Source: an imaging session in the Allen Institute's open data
# Inhibitory neurons that prefer a blank screen to flashed pictures, and one picture that slowly turns them up

A picture flashed for a quarter of a second might be expected to raise inhibition in the visual cortex briefly and then let it return to rest. In this mouse the flashes did evoke brief responses, but these rode on slower changes that were often larger. A quarter of the inhibitory neurons, concentrated just under the cortical surface, were more active facing an empty grey screen than facing the pictures. Each of eight familiar pictures set its own sustained level of activity, and one took about four seconds to lift most of the network. Drinking a reward lowered activity in nine cells out of ten.

The animal also supplied an unplanned control. It stopped doing its task after 38 minutes but went on running, so the loss of engagement can be partly separated from locomotion.

## The circuit and the experiment

Cortical inhibitory neurons fall into a few families, known from other work. Parvalbumin (PV) cells follow local excitation and inhibit the cell bodies of pyramidal neurons. Somatostatin (SST) cells inhibit their dendrites. Vasoactive intestinal peptide (VIP) cells are commonest in the upper layers and mainly inhibit SST cells, which inhibit them in return. Layer 1 holds further types, including neurogliaform cells.

Here all these families were targeted together with the calcium indicator jGCaMP8s, in a 20-week-old male mouse. A two-photon microscope recorded 531 cell bodies in primary visual cortex about 11 times a second, in eight planes 400 µm wide and 36 to 304 µm deep. That spans roughly layer 1 and layers 2/3. No cell appeared to be counted in two planes. The cells' molecular identities are not available, so every family name attached to them below is a guess. Percentage changes refer to fluorescence, generally relative to a cell's mean during the task, and are not firing rates. Glow from the surrounding mesh of axons and dendrites, the neuropil, is subtracted.

The mouse was at the last stage of training in change detection. A natural picture appeared for 0.25 s every 0.75 s, with grey in between, and repeated until another replaced it. Licking after a change earned water. No flashes were omitted. Five minutes of steady grey came before and after the hour-long task, and five minutes of a natural film closed the session.

In the first 35 minutes the mouse reported 130 of 174 changes and licked on only 1 of 25 completed sham changes, though early licks cut short 28% of trials. After its last reward it let 124 changes pass. It ran for 86% of the task, and its overall mean speed was 32 cm/s. The findings therefore describe the cortex of a running animal.

## 1. Flashing pictures switch one set of inhibitory cells down and another up

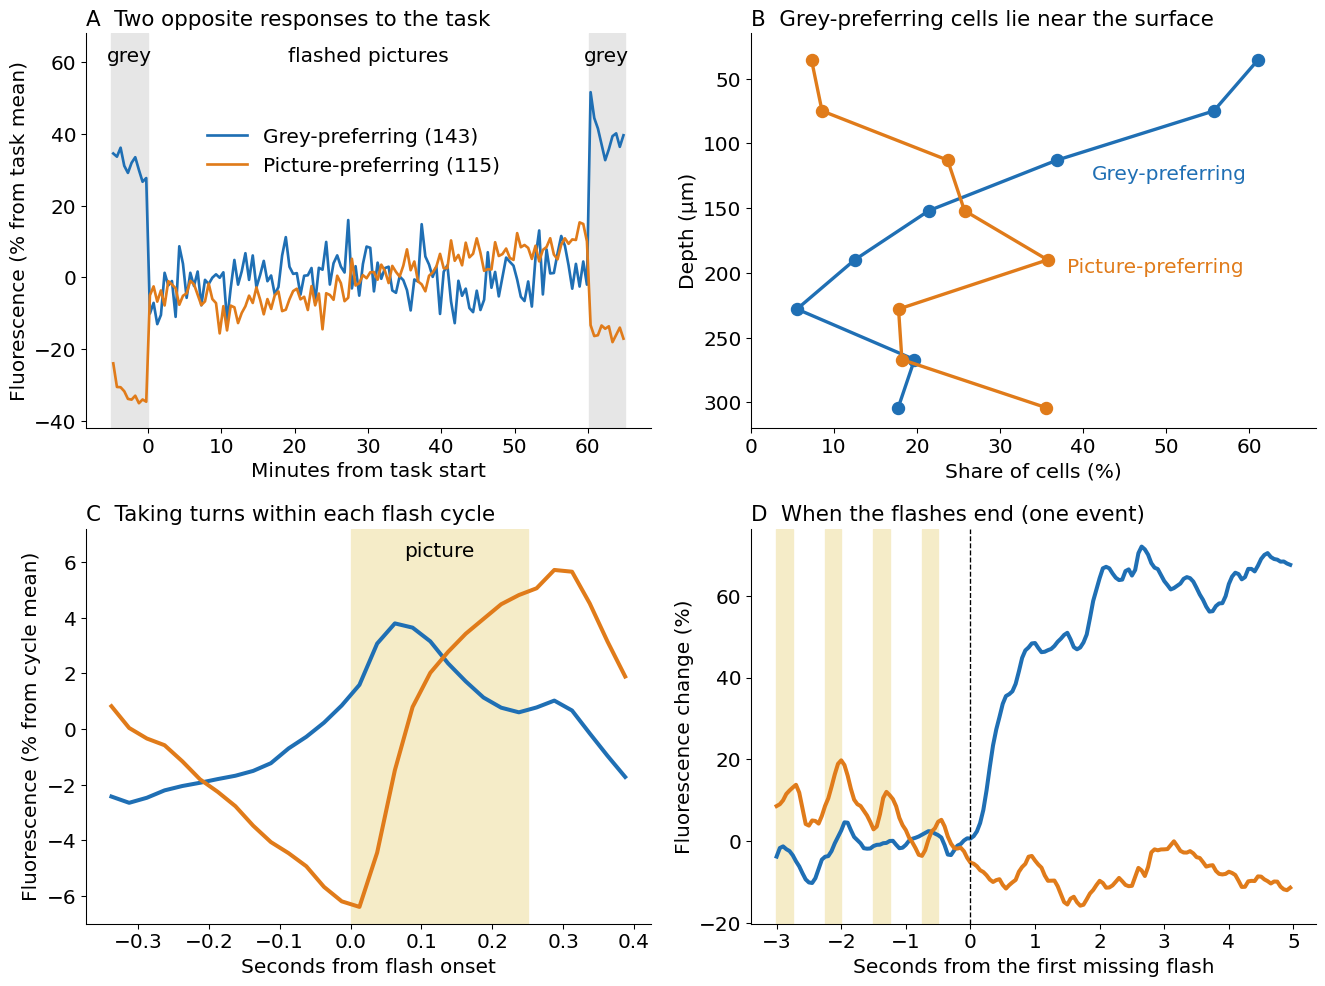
When the flashes began, 143 cells (27%) became less active, and they rose again when the flashes ended an hour later (panel A). These grey-preferring cells were at least 10% brighter on grey at both transitions, with a median of 29%. Another 115 cells (22%) did the reverse. These picture-preferring cells were a median 27% dimmer on grey. The two sets are the ends of a continuum, with half the population between them, and shrink to about 90 and 55 cells if neuropil is not subtracted.

A cell's behaviour at the first transition predicted its behaviour at the second (correlation 0.80). Arbitrary moments within the task produced only about six cells of each kind. The comparison holds with the mouse running and not licking, and the neuropil changed by no more than about 5% at any depth.

Depth mattered greatly (panel B). Grey-preferring cells made up 61% of the cells at 36 µm, 56% at 75 µm, 21% at 152 µm and 6% at 228 µm, before recovering to nearly 20% in the two deepest planes. Picture-preferring cells were rare in the top two planes, at 7–9%, and made up 18–36% below them.

Not every scene held the grey-preferring cells down so firmly. During the closing film they stayed 19% above their late-task level, against 35% on grey, and about a third were brighter than on grey. Those at 36 µm, however, were suppressed almost as much as by the flashes.

Other work shows that familiar pictures suppress VIP cells in this task (eLife 2020, PMC7043888), and that VIP and SST cells have complementary contrast preferences (eLife 2020, PMC7591255). One possible mechanism is that pictures recruit SST and PV cells, which then hold down the superficial cells. It cannot be the whole story, since the film drove picture-preferring cells as strongly as the flashes did. The abundance of grey-preferring cells at 36 µm suggests that layer 1 types take part as well as VIP cells.

## 2. The two sets take turns within every flash cycle

Grey-preferring cells began to climb before each picture arrived (panel C). They peaked less than 0.1 s after its onset and then fell while it was still on the screen. Picture-preferring cells reached their minimum at onset and peaked 0.25 to 0.3 s later. A reliable rise late in the grey gap occurred in 66% of grey-preferring cells and 10% of picture-preferring cells. A preference measured over minutes thus predicted timing within a fraction of a second.

The end of the task suggested how much activity the flashes were holding back (panel D). Between half a second and one second after the first flash failed to appear, grey-preferring cells had risen by 41%, and by two to four seconds they had risen by 64%. This was a single event, but it exceeded the rise after any of 1,392 ordinary flashes late in the task. The mouse was slowing down as it began.

Such ramps are known in VIP cells and are often read as anticipation. A simpler account fits much of what happened here: each picture suppresses the cells, and they start to escape during the gap. They were already highly active before the day's first flash and stayed so for five minutes after the last, so their high level needs no imminent picture. The abruptness of the final surge still leaves room for an added surprise signal.

## 3. One picture raises most of the network over several seconds

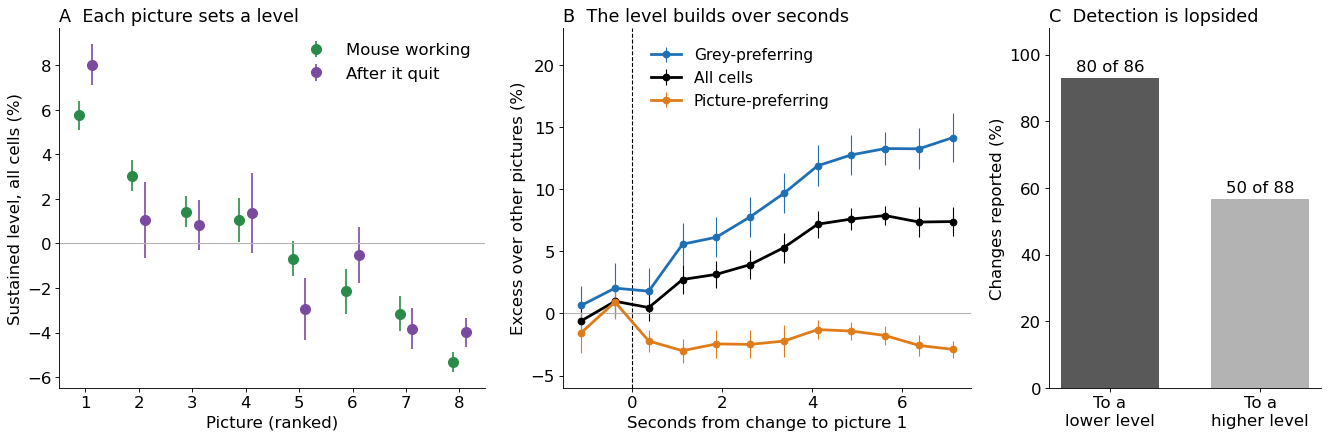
Once a picture had repeated a few times, the population settled at a level characteristic of that picture (panel A, where pictures are numbered by rank). With slow drift removed, picture identity explained 39% of the variation in this level across 325 runs of repeats. The eight levels were much the same while the mouse worked and after it quit (correlation 0.90).

Picture 1 stood apart. It held the average cell 7.4% above the other seven pictures, which is more than the roughly 4.5% evoked by an ordinary flash. It raised 64% of cells and lowered 17%. The excess was 8–11% down to 228 µm but absent at 304 µm, and was just as large in the grey gaps between flashes. Grey-preferring cells gained 13.5%, whereas picture-preferring cells lost 2.7%.

The level developed slowly (panel B). In 24 runs without licking, the excess was only 0.5% during the first flash cycle and reached 7–8% by the sixth, about four seconds later. When another picture took over, about two-thirds of the excess vanished within two flashes and the rest within about three seconds.

Running does not explain this: speed averaged 36 cm/s with picture 1 and 37 cm/s with the others. Blood flow is a more serious rival, because it alters fluorescence on this timescale (eLife 2025, PMC12119086). But the neuropil rose by 3–4% around both sets of cells, while before its subtraction grey-preferring cells rose by 10% and picture-preferring cells by under 1%. The latter's small loss is therefore uncertain, but a shared optical change is unlikely to separate the sets so widely.

Slow sensitization of VIP and PV cells during sustained stimulation is known (Nature Communications 2022, PMC8873261). This session shows a similar build-up that depends on the picture and accumulates across interruptions. My guess is that picture 1 suppresses the superficial cells poorly, letting the circuit drift towards its grey-screen state. The cells that gained most from it tended to prefer grey (rank correlation 0.47), and its repeats evoked the weakest response of the eight in the first 0.1 s, though a middling one over the whole flash.

Two results go against a simple version of that idea. Picture 2 evoked the strongest flash response and yet set the second-highest level. And across pictures, the flash response of picture-preferring cells did not predict the level of grey-preferring cells (correlation near zero). A picture-dependent change in pupil size or arousal also remains possible, since no eye measurements were available.

## 4. Inhibitory cells register changes that the mouse misses

The first flash of a new picture evoked a larger response than later repeats of the same picture. The figures were 7.7% against 4.5% on reported changes, 8.8% against 5.1% on changes missed before the mouse quit, and 6.6% against 3.8% afterwards. The ratio was 1.7 in all three cases. The pattern across cells identified the new picture on 55 of the 56 misses before quitting.

The change signal therefore did not depend on the decision. Its probable source is adaptation: inputs carrying the repeated picture weaken, and a new picture arrives through fresher ones. The mouse's failures did not come from a lack of picture information in this part of cortex.

Its errors were lopsided, however (panel C above). It reported all 23 changes to picture 8 but only 6 of 24 changes to picture 2. With pictures ranked by the levels they set after the mouse had quit, so that rewards could not shape the ranking, it had reported 93% of changes towards a lower level and 57% of changes towards a higher one.

This is a lead and no more, noticed after seeing the data. Pictures 2 to 4 were nearly tied, and depending on their order, between 1% and 8% of arbitrary rankings gave so large a split. A graded version of the relationship was not convincing (p = 0.10). The level also builds too slowly to cause a decision made in about 0.6 s. If the link is real, some property of the pictures may govern both how noticeable they are and how strongly they suppress these cells.

## 5. Drinking lowers activity in nearly every inhibitory cell

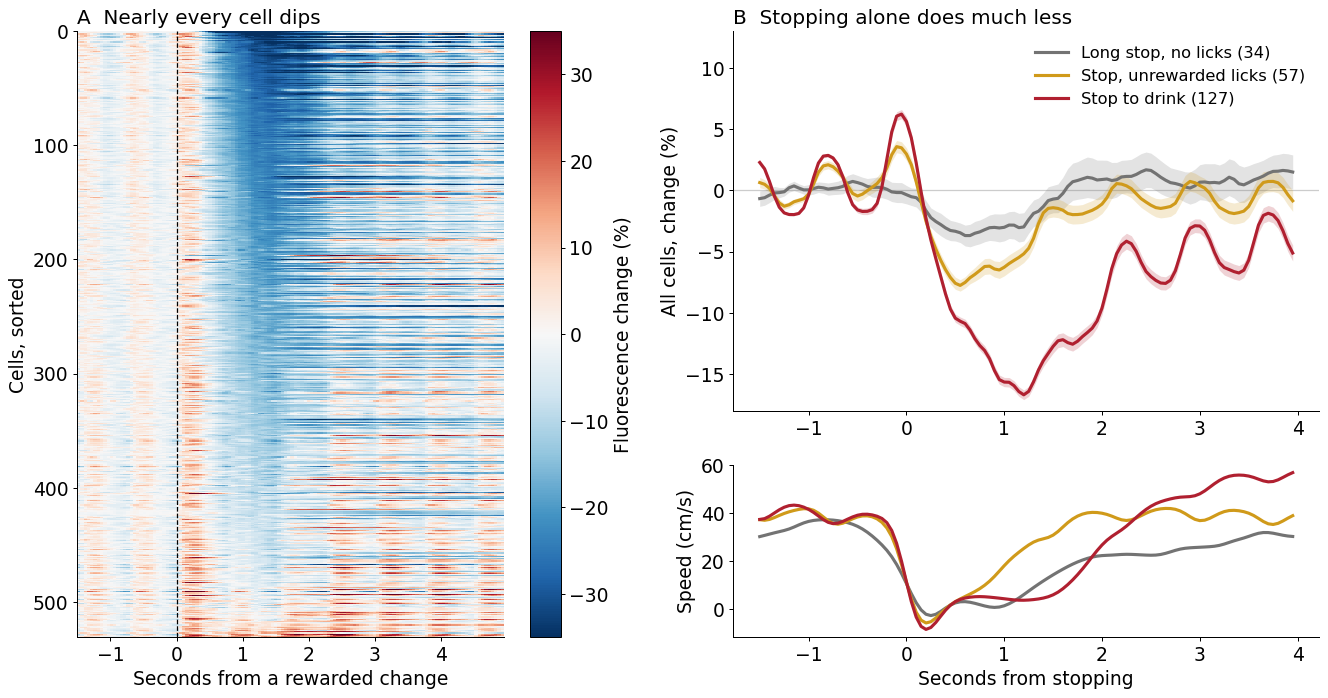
After a reported change, the brief visual response gave way to the most uniform event examined (panel A). Between 0.75 and 1.5 s after the change, 487 of the 531 cells (92%) were reliably below their earlier level and only 13 were above it. The average fall was 14%, and it appeared at every depth. Missed changes produced no average fall.

The mouse halted to drink, and running is known to excite many inhibitory cells, so stopping is the obvious explanation. It appears to account for only a part (panel B). Stops to drink lowered activity by 12.7%. Briefer stops with unrewarded licks lowered it by 6.7%, so the act of licking may matter as well as the water. Long stops without licks, at similarly low speed, lowered it by 3.2%. Nearly all of those lick-free stops came after the mouse had quit, so the comparison is imperfect. Cell bodies slipping out of focus is an unlikely cause, because the diffuse neuropil also dimmed, by 12%. Some shared optical dimming remains possible, though the fall varied about fourfold between cells.

The two sets recovered differently. Picture-preferring cells were back above their starting level within three seconds. Grey-preferring cells were still 12% down at that point, although the mouse was by then running faster than before the change, at 50 against 37 cm/s. A little of this lag may reflect the new picture's lower level.

The direction is unexpected. In mice first learning an auditory task, reward activates most VIP cells across the cortex, including visual cortex (eLife 2022, PMC9683790). In this trained, fast-running mouse, even the VIP-like cells fell. My guess is that drinking withdraws an excitatory or neuromodulatory drive that running and watching had kept high. Cortical inhibition is tightly coupled to local excitation (eLife 2020, PMC7324160), so the dip may mark a quieter circuit as a whole. It need not mean that pyramidal cells were released, and they were not recorded.

## 6. Superficial cells sink as the mouse gives up

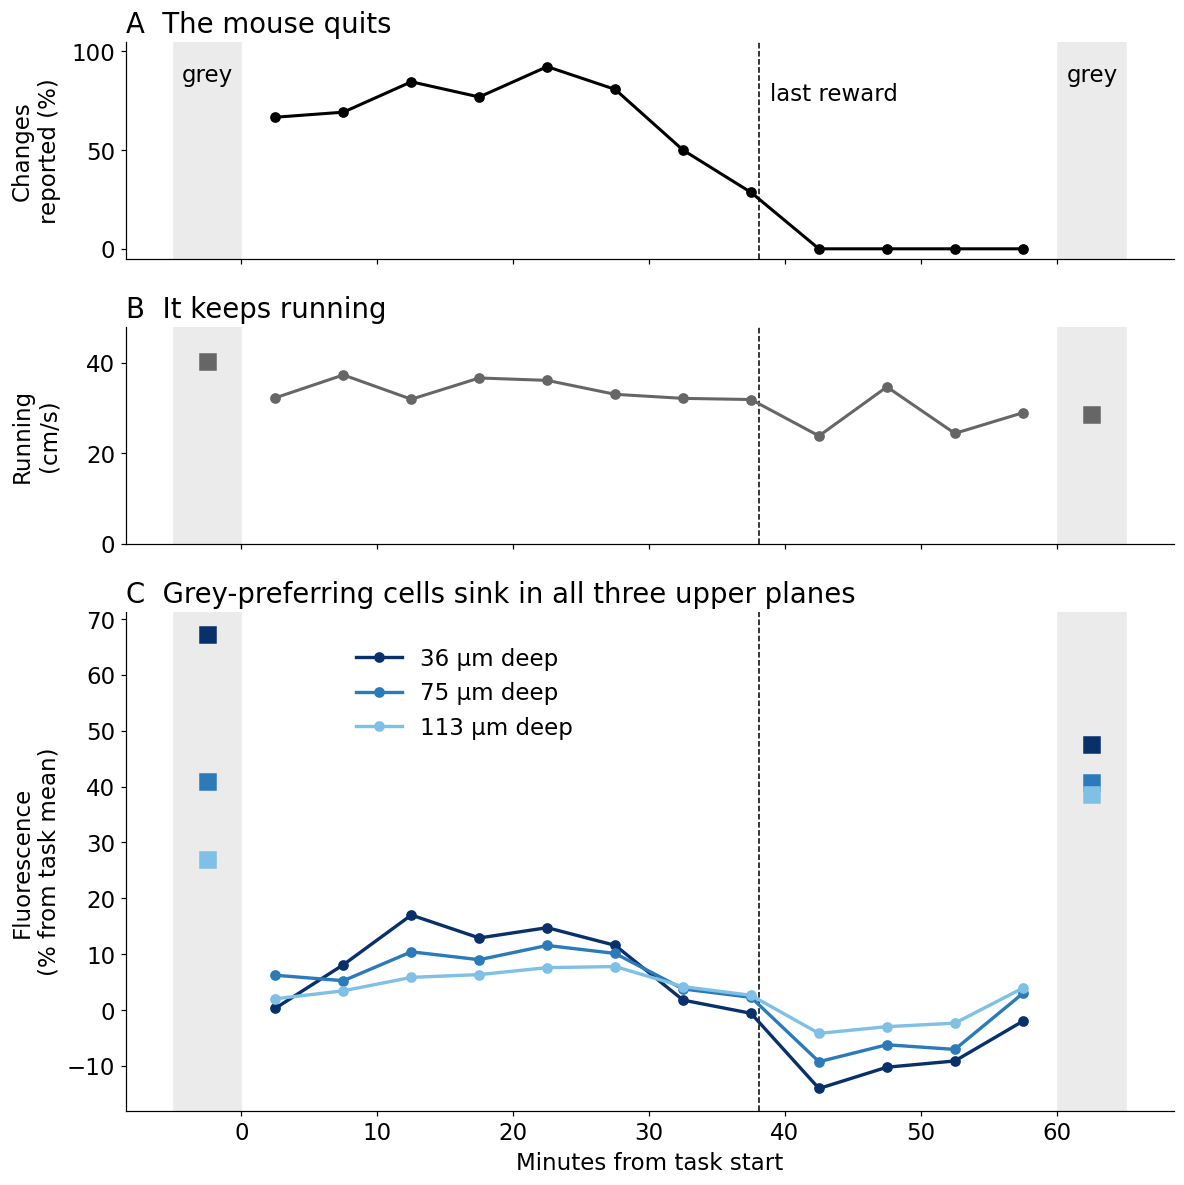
The 92 grey-preferring cells in the top three planes, a group singled out after seeing the data, followed the mouse's performance. They rose over the first quarter of an hour, stayed high while it worked well and sank as it quit. Across twelve five-minute periods, their activity correlated with the share of changes reported at 0.91. With picture and running speed matched, they were 11% dimmer after quitting than during work.

Brightness also drifted, for unknown reasons. Between the two grey periods the median cell brightened by 24%, and cells at 190–228 µm by about 50%, although the focal planes moved by no more than 1.5 µm. The superficial grey-preferring cells dimmed by 12% at 36 µm, held steady at 75 µm and brightened by 9% at 113 µm (squares in panel C).

Steady drift does not explain the sinking, however. Measured against each cell's own trend on grey, the fall was 10–12% in all three planes. On the same measure, other superficial cells fell by 5% and deeper cells by only 1%. Picture-preferring cells kept an unchanged flash response, at 7.9% during work and 8.0% afterwards.

The superficial cells' ramp before each flash also shrank, from 2.6% to 1.4%. About half of that difference may be related to movement. The working mouse slowed by about 6 cm/s with every flash, and by only 2 cm/s after quitting.

A plausible mechanism is that cholinergic or top-down input to the upper layers helps these cells resist suppression by the pictures while the task matters. But the mouse quit only once, so engagement cannot be separated from satiety or arousal. In the last five minutes the cells also recovered nearly to their level of the first five, with no return to work.

## 7. Dense, broadly tuned activity still identifies the picture

These neurons were far from sparse. Ninety percent rose with the average flash, including cells already climbing before it, and the median cell responded to seven of the eight pictures. Its sparseness was 0.22, on a scale where 0 means equal responses to all pictures and 1 means a response to only one. Activity fluctuated continuously. Only 1% of cells had the strongly skewed traces (skewness above 2) that rare, large calcium events produce.

Small differences between cells nevertheless added up. The population's response to a single flash identified the picture 94% of the time in held-out runs, against a chance level of 12.5%. After a few repeats, activity in the last 0.2 s of the grey gap identified it more than 99% of the time. Lingering calcium contributes to that figure, so it does not prove that spiking holds a memory.

Sustained preferences were more stable than flash responses. Between the first and last 20 minutes, the median cell's profile across pictures correlated at 0.79 for sustained level and 0.59 for flash response. Interleaved runs gave 0.90 and 0.75, so preferences shifted modestly, with time or with quitting. By sustained level, 56% of cells kept the same top picture, against 66% between interleaved runs, and the population pattern from the first 20 minutes identified pictures in the last 20 with over 99% accuracy.

The probable basis is that each inhibitory cell pools many excitatory neighbours, which broadens its tuning but leaves a consistent bias.

## What the session suggests

In this one mouse, inhibitory activity had a fast part and a slow part. The fast part marked each flash and each change, largely regardless of what the animal did. The slow part depended on whether pictures were present, which one was repeating, whether the mouse was drinking and, possibly, whether it was still working. The superficial grey-preferring cells appeared sensitive to all four. If many of them are VIP or layer 1 cells, they are well placed to adjust how pyramidal dendrites receive each new picture. Testing that would require the cells' molecular identities and a recording of their targets.

